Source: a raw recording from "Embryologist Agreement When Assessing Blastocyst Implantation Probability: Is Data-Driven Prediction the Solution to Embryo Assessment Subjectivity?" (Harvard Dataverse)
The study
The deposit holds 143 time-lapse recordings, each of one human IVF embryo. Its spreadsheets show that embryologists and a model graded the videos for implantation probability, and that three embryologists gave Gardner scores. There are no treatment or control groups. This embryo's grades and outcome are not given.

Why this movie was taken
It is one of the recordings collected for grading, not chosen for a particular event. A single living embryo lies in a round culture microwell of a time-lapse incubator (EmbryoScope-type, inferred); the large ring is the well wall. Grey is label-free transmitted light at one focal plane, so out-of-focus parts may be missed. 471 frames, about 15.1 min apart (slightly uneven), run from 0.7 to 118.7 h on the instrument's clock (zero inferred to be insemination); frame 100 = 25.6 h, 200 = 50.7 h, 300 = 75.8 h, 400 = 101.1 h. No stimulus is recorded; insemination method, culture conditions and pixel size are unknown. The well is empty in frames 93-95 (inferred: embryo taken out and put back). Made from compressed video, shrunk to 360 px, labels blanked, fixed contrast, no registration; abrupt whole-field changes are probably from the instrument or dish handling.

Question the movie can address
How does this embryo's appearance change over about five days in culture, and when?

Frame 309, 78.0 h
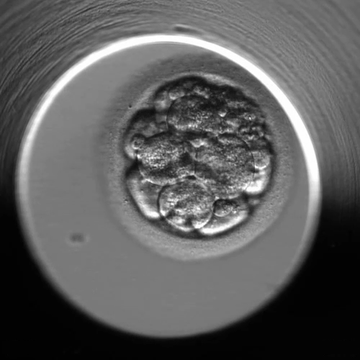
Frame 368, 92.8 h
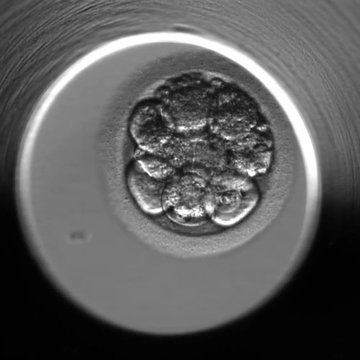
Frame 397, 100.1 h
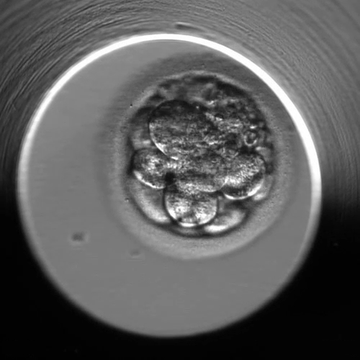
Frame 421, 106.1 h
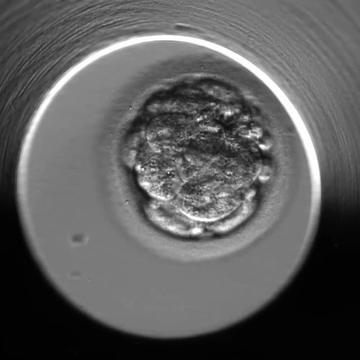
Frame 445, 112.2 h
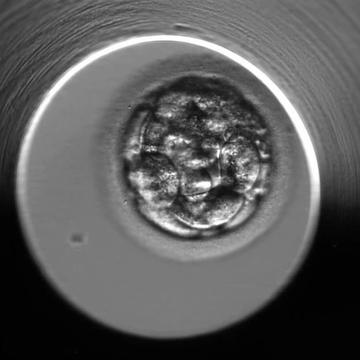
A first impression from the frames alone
Two excluded blastomeres stay apparently undivided for about 47 h, then flatten into the outer layer. The frames show two pale lower peripheral cells in place from about 66 h. They remain outside the compacted mass as crescents at 105-108 h and lose their separate outlines in a smooth rim by about 113-114 h. No division of either is noted while neighbours divide. In human embryos, cells excluded from compaction are often thought to be discarded or abnormal. Late recruitment of slow or arrested cells into trophectoderm would be a different fate. Continuity and incorporation are inferred from one plane.

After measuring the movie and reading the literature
Two late-flattening rim cells in a human embryo
Two cells at the edge of a human embryo showed no visible division for about two days, lay outside when the others packed together, and then flattened against the rim as the cavity opened, but it is not shown that either one joined the outer layer.

The decisive tests could not be run: there are no other focal planes, no nuclear or membrane marker, and the movie ends before any collapse. Whether the cells truly never divided, and whether they ended inside the outer layer, is therefore untested.

What is seen is this. Two pale cells sit against the zona in the lower half from about 66 h. The left one is born at frames 259-263, when a large blastomere divides into it and a central neighbour; the right one seems to be an older cell pushed aside by that division. Frame-by-frame viewing shows no furrow in either of the two up to frame 450. Their edge notches run along a rim kymograph from frame 262 to about 448, with one scrambled interval near 99-101 h after which the left cell has shifted. Decorrelation peaks at 0.65-0.82 around the known division and is near 0.01 in both cells at 75-87 h, but smaller peaks follow at 99-100, 108-110 and 113 h. Only the first of these coincides with the neighbour's division. An absence of division is well supported to about 99 h and uncertain afterwards.

Two parts of the first reading are corrected. The pause is not particular to these cells: most of the visible embryo is nearly still at about 77-87 h, and the central neighbour divides only at 100.4 h. And nothing is compacted until about 103-105 h, so the cells are excluded for about 10 h, not 47 h. At 112.7-113.9 h, as cavities open, the crescents vanish and the rim becomes smooth, with no stage jump.

Of three other movies, one repeats the sequence: in FRGD_1414 a large granular cell outside the compacted mass becomes flush with the rim. It also supplies the strongest counter-evidence. When that blastocyst collapses, a pale body lies outside it at the same arc. Its identity is not proven, but a smooth rim plainly does not establish joining.

The best explanation is that two slow outer cells in a slow embryo compact last and are flattened by cavity opening; entry of at least one into the trophectoderm is about even. The nearest opened paper already describes reintegration of blastomeres by re-compaction as common, and defines excluded cells as staying out. What is left is a single-embryo case of apparent late flattening, not a demonstrated change of fate. The source record does not mention it, and its paper, and other key papers on excluded cells, could not be read.

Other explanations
1. The cells stay outside, squeezed between trophectoderm and zona (about 0.35). For: FRGD_1414 after collapse, 1 of 1 collapse seen. Against: no double contour at f456-471, though a thin one would not be resolved.
2. One or both divided out of plane, or L was replaced, at f393-400, f428-434 or f448-449 (about 0.35; can coexist with either fate). For: peaks, shift of L. Against: no furrow in every-frame viewing.
3. Pale means arrested or abnormal: weak. The tone is at least partly oblique shading and thinness at the rim; other rim parts look pale too. A round body in R at f338-370 could be a nucleus or vesicle.
4. Instrument or processing artefact: unlikely for the two cells and their smoothing. Registered shift is at or below 1 px except a step at f455, after the smoothing. Focus appearance changes near f381-392, which could contribute to the apparent shift of L. The single plane could produce the apparent lack of division and the apparent merging; compression and shrinking could hide a thin membrane.

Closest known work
Nearest: PMC9883889 (opened in passages). Time-lapse of 281 morulae; excluded cells are defined as staying out of the blastocyst, and re-compaction as reintegration of blastomeres into the morula (59.8% of morulae); partial compaction goes with delay. Same: uncompacted cells rejoining, late timing. Left as new: only an apparent single-cell case of cells outside the morula flattening at cavity opening, not shown to be joining.
PMC5575028 (opened in passages): excluded cells with abnormal mitoses stay outside the blastocyst, with genome loss; an alternative fate that this movie does not exclude.
PMC10772106 (opened in passages): excluded and extruded classes, self-correction idea; no rejoining in the passages read.
PMC7571684 (opened in passages): cells cleaving earlier in the fourth division can enter the inner cell mass; late cleavers in trophectoderm would fit. Does not address exclusion in the passages read.
PMC13124717 (opened in passages): partial compaction and outcome only.
PMC10310642 (not opened, abstract only): arrested cells expelled from blastocysts.

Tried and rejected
First polar edge map off-centre, discarded. In the recentred one the intensity kymograph is used; roughness before ~f410 is contaminated by the zona and was withdrawn as a baseline. The FRGD edge map is defeated by zona debris and not used. Fixed-box decorrelation cannot separate a cell's own division from displacement. Cell volume was not measured, since one plane gives only a section.

